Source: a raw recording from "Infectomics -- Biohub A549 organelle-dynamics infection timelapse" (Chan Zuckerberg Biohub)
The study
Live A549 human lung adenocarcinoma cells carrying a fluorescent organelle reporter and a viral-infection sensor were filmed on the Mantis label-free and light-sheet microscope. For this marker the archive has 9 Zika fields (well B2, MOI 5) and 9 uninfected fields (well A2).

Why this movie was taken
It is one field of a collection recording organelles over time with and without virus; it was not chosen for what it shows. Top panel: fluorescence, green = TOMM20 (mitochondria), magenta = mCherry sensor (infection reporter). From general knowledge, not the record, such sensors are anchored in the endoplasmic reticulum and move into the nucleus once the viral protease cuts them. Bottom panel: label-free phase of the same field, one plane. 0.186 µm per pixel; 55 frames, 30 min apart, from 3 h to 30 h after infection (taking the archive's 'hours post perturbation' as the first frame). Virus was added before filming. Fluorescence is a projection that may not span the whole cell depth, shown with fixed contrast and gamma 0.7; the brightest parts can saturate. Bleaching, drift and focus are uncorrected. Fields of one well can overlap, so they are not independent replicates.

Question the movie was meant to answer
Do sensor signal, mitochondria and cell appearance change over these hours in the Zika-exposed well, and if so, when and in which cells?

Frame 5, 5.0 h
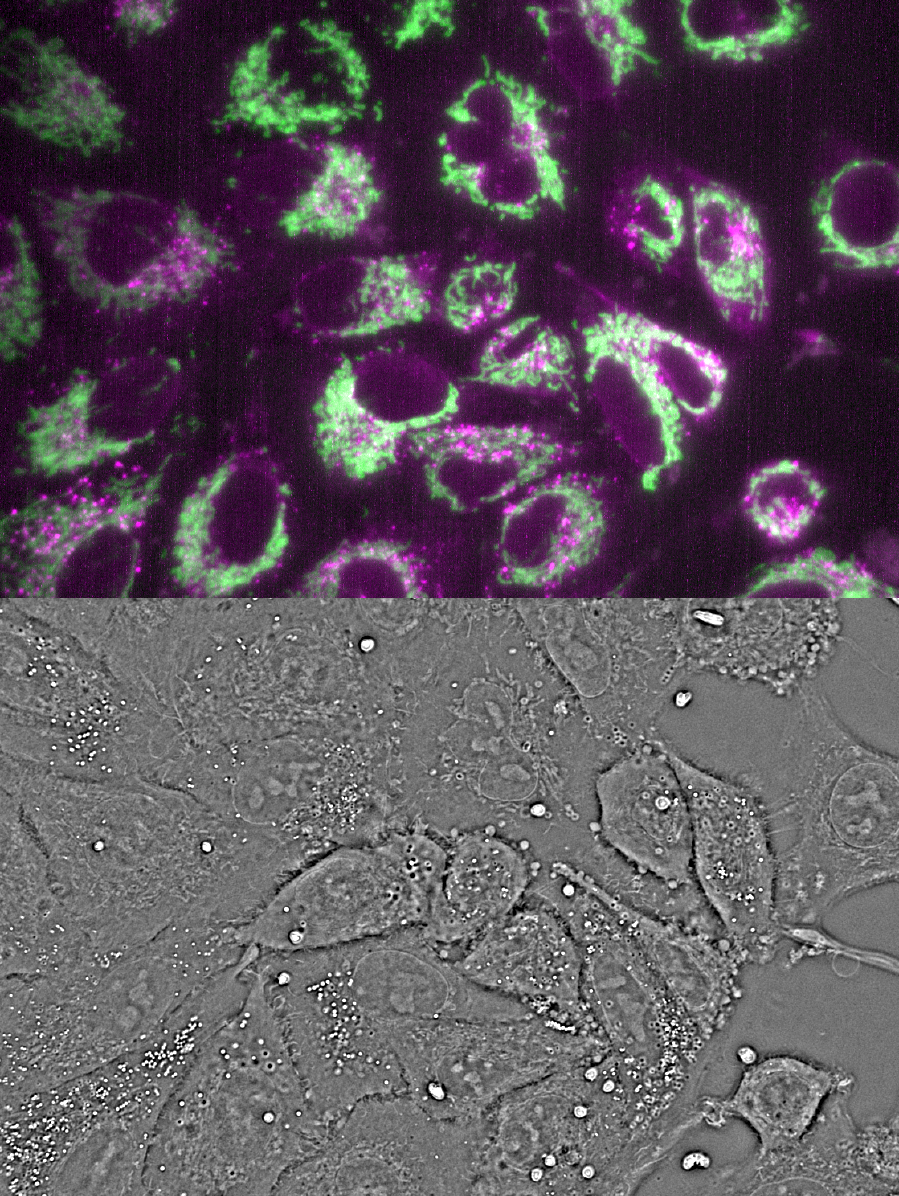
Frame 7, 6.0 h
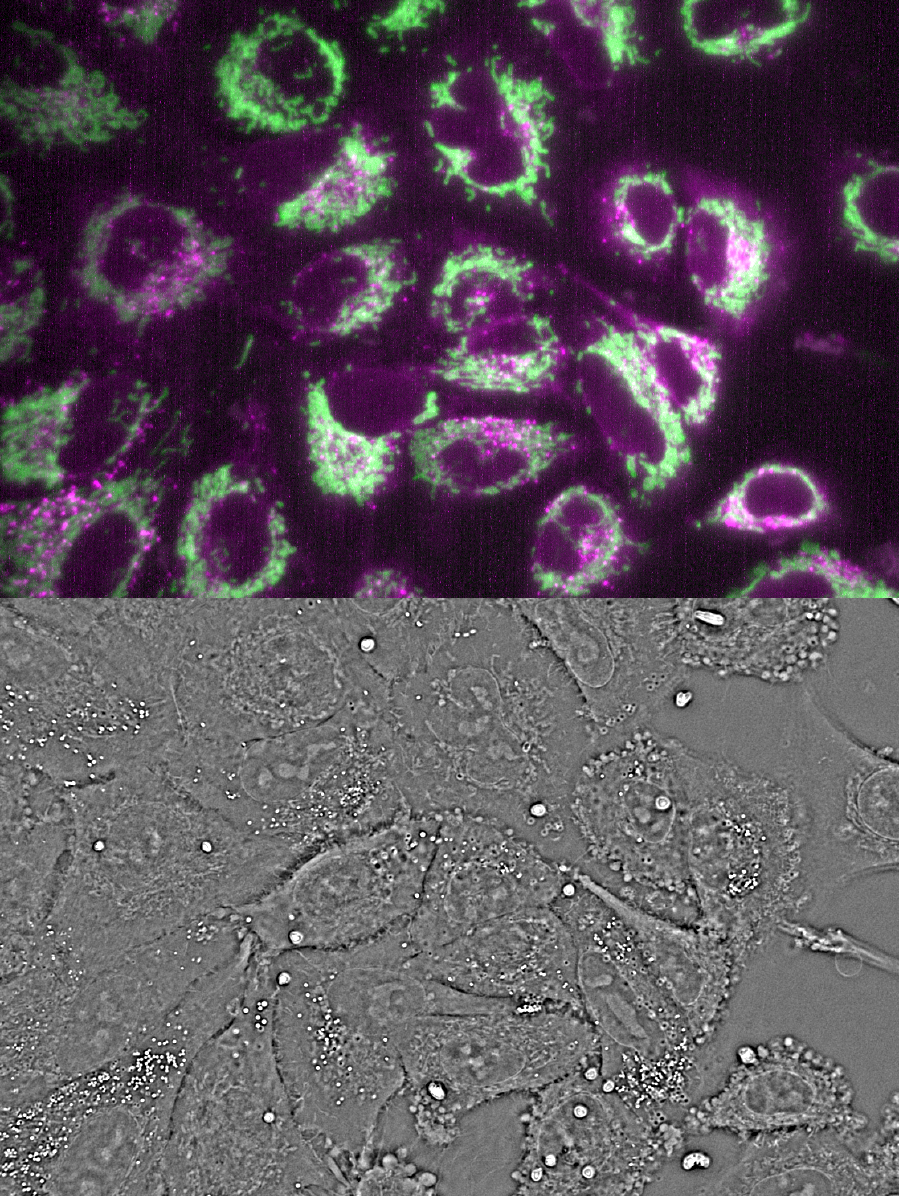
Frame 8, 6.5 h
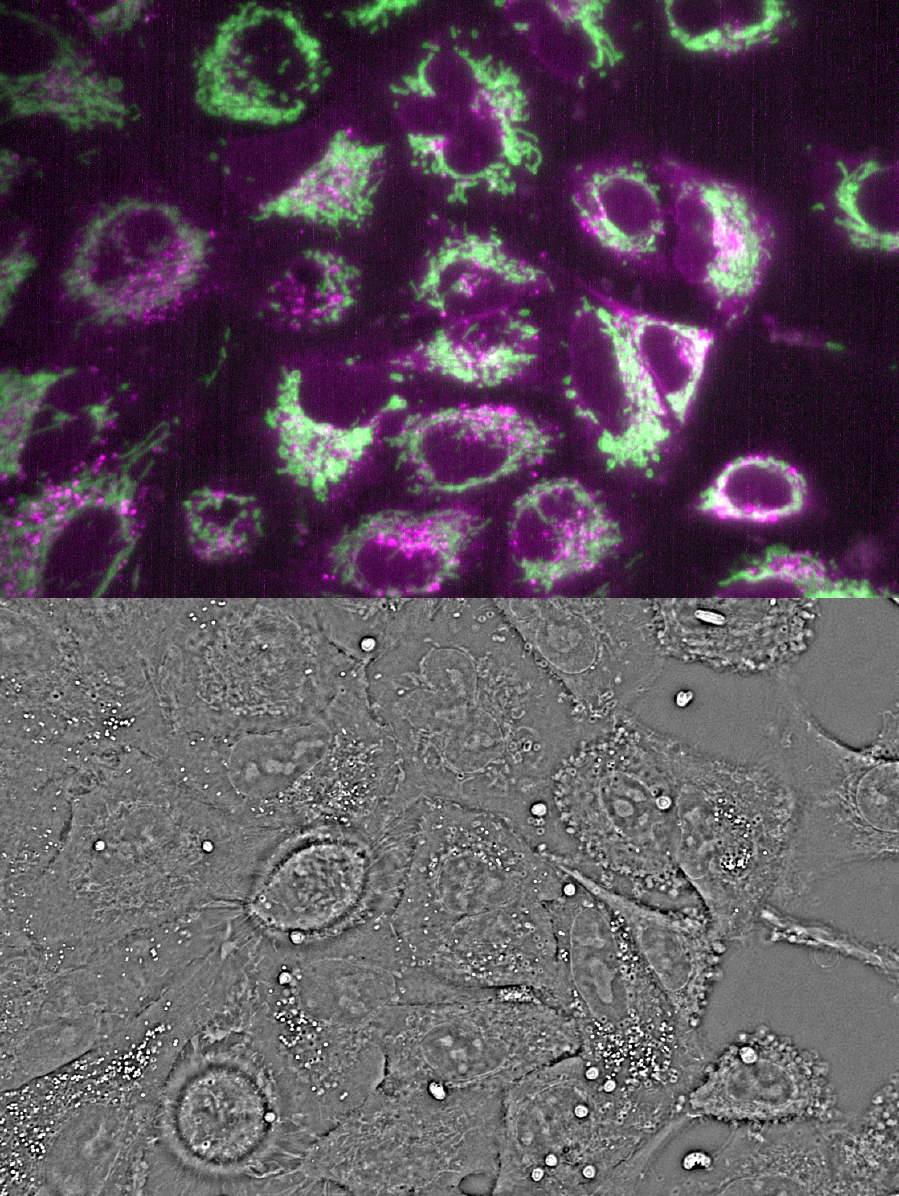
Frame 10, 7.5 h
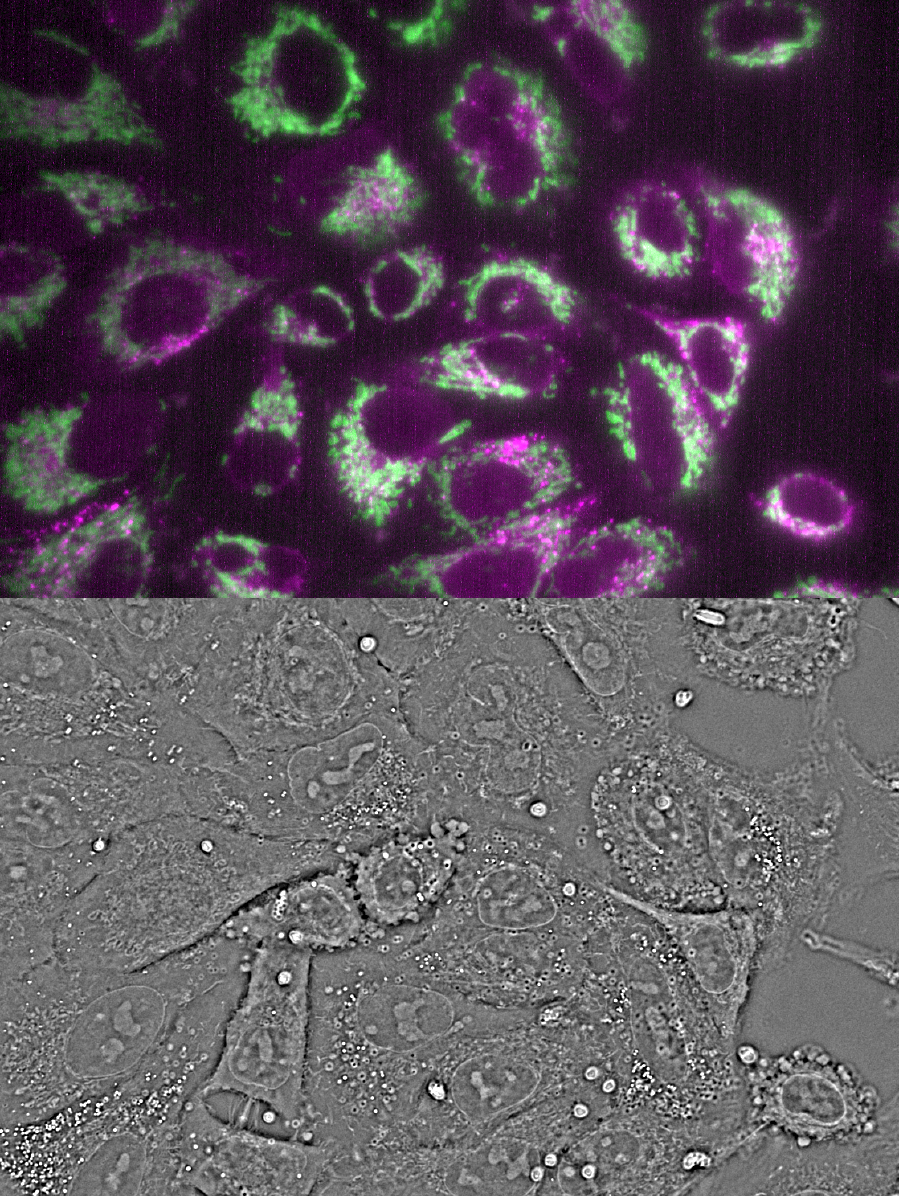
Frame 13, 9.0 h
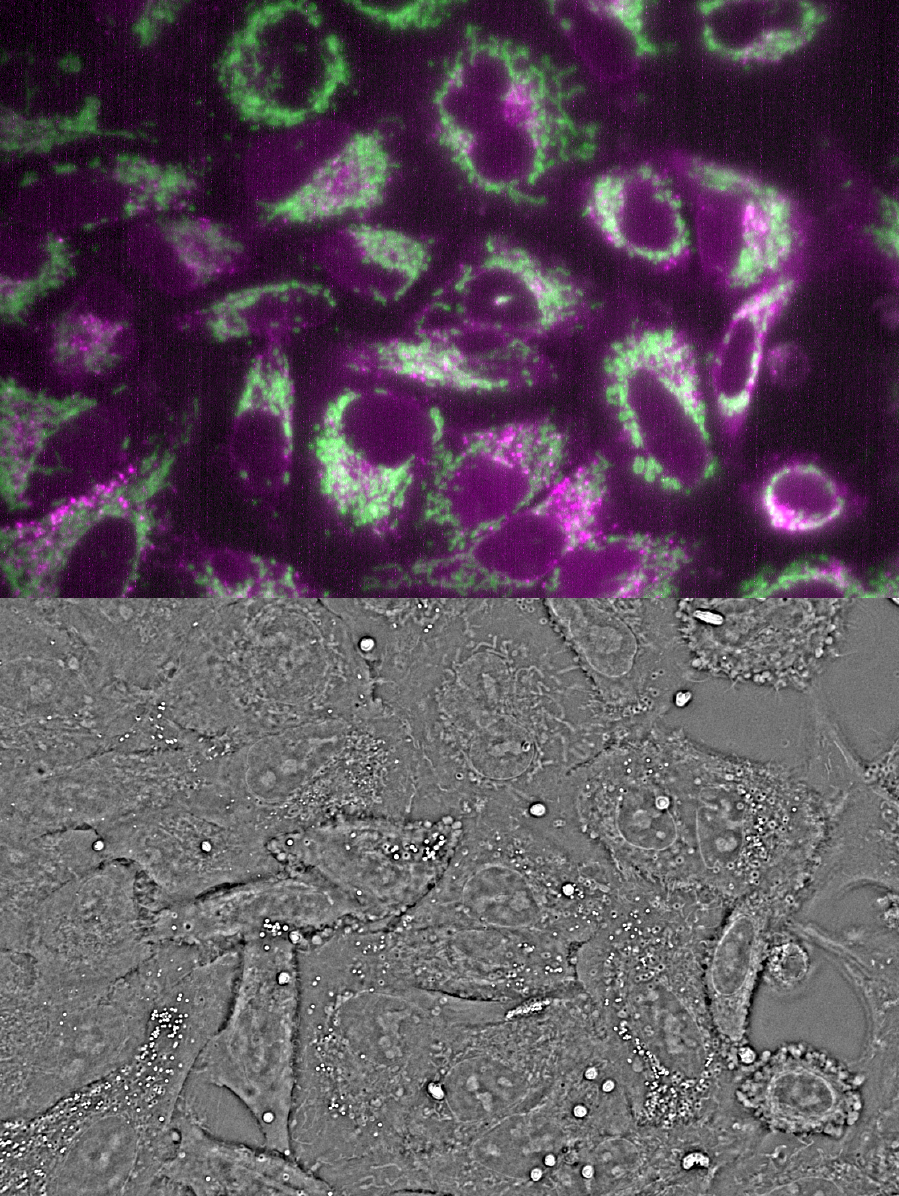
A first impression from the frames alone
Cells that divided after virus addition may be the late, weak or non-responding ones. Seen: the early strong responders that can be followed back (compact edge, heaped, elongated and lobed-nucleus cells) show no division from 3 h. Of the four daughters born about 5 h, three keep dark nuclei to 30 h and the fourth responds only after about 15 h. Daughters born about 7 h appear to become moderate-signal cells, and the 11-11.5 h daughters stay dark, although they carry little sensor. The notes treat this as lineage. Division itself may be the better predictor. Inference: mitosis could interrupt entry or early translation, disperse the ER while replication sites are being founded, or dilute a small founding set of viral genomes. The reverse is also possible: uninfected cells may simply be the ones free to divide. Numbers are small and some lineages are uncertain.

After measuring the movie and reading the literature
Cells that divide early may show Zika later
Among hand-picked cells in five Zika-exposed fields, 2 of 24 cells born from an early division had switched on the infection sensor by 14 hours, against 18 of 34 cells that had not divided early, but most of the newborn cells switched on later and the difference is uncertain when sister cells are counted once.

What could not be tested comes first: no viral RNA or NS3 stain, no blinded tracking of all nine fields, and no count of divisions in the uninfected control. The strictest statistic available, one value per lineage permuted within fields, gives p = 0.15 with the earlier sister and 0.035 with the later. The result is suggestive only.

In the main field the first reader's description mostly holds. The four named undivided cells switched on at 12-14.5 h; three of four daughters born about 5 h stayed dark to 30 h and the fourth switched on at about 19 h. The list was selective, though. A probable daughter at the lower edge switched on at 12 h, and two undivided cells, one with the most sensor of all, never did. The dark upper-sheet daughters carry too little sensor to judge.

Across five Zika movies (four independent regions of one well) I followed 66 hand-picked sensor-bearing cells. By 14 h, 2 of 24 daughters had switched on against 18 of 34 others; by 20 h, 15 of 22 against 26 of 31. Median onset is 17.5 h against 14.5 h. Two criteria based on each nucleus's own rise agree; under the stricter one the gap is still present at 20 h (9 of 21 against 23 of 31), so it is not purely timing on every measure. Dark cells followed to 20 h or more were six daughters, from four lineages, and four undivided cells. All four regions lean the same way; none is significant alone.

Could the data format produce this? The projection may not span the cell's depth, and newborn cells are thick, so perinuclear haze can lower the ratio and hide a weak nuclear signal. The own-minimum criterion lessens this without removing it. Gamma was inverted before measuring; saturation could affect only the brightest perinuclear regions. Stage jumps, keyframes 1-3 h apart and uncertain lineages add error. None of these makes the sensor-filled nuclei themselves: the uninfected field had one detection in 11 frames.

Cause is untested. Early divisions preceded the earliest sustained onset (10 h), so visible responders were not simply barred from dividing. But all four tracked late dividers were dark beforehand, which fits the reverse reading that less-infected cells remain free to divide. Later division did not mean later onset (rho -0.04).

The nearest paper opened, a dengue reporter study (PMC9640912), shows similar per-cell timing; its passages do not treat division. What remains new is a tentative association: early division with later onset, not with failure to respond.

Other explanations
1. Reverse direction: less- or later-infected cells are the ones free to divide; about 30%. For: no tracked cell was seen dividing after its nucleus filled (not an exhaustive search), and the 4 of 4 tracked late dividers were sensor-dark until division. Against: early mitoses precede detectable sensor activity and most daughters respond later. Not excluded.
2. Chance plus shared sister fate; about 30%. For: sisters often agree (both cen and both other3 E daughters dark; both a1/a2 respond); lineage p 0.15 or 0.035. Against: same direction in four regions.
3. Measurement or selection bias; about 20%. Newborn cells are compact and hazy, and unblinded picking or late-starting tracks could shift onset. Against: own-minimum criterion and late-start correction keep the difference; but a hazy newborn nucleus may itself bias neither criterion to zero.
4. Sensor-poor cells divide. Fits the upper-sheet pair and three green-only dividing cells in other2. These were excluded, so it explains only the reader's 11-11.5 h dark daughters.
5. Dose or cell resistance unrelated to division. For: undivided sensor-bearing cells that stay dark (main rightmag and topright, other2 topdark, other5 i). Probably explains many dark cells.
Shares overlap.

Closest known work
Nearest opened: PMC9640912 (passages): protease-cleaved ER reporter in dengue-infected U2OS cells; nuclear translocation from about 8 h, absent in mock, scored per cell. Same kind of readout; the passages returned none on cell division. Left as new here: only an uncertain association between early division and later onset, for Zika in A549.
PMC12197577 (opened, keyword search only): review of live imaging of Flaviviridae; no match for cell cycle, division, mitosis, daughter, heterogene.
PMC3715512 (abstract only): influenza prefers G1 cells; other virus.
PMC3497033 (abstract only): cell-cycle arrest reduces Ebola infection.
PMC5473577 (abstract only): rotavirus arrests cells in S/G2; the reverse direction.
PMC5180086 (abstract only): Zika causes mitotic abnormalities and less proliferation in neural progenitors; effect of virus on division.
PMC5826272 (abstract only): extreme cell-to-cell heterogeneity of dengue/Zika abundance; a general alternative for dark cells.

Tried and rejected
- 'Non-responding' as the divided class: 19/29 daughters respond and undivided dark cells exist.
- Sensor level as driver: no correlation with onset.
- Dependence of onset on division time: none.
- Whole-frame 'red high, green low' area: failed to separate control from Zika (control up to 0.49 of the frame). Replaced by centre/surround contrast at mitochondrial holes, which did.
- Counting mitoses in the control and late phase sheets: pictures ran out, not done.
- The other2 pair near (340,300) as fast daughters: looks like one binucleate cell in phase, counted once as undivided; if it was a pair born before filming it would be another fast exception.

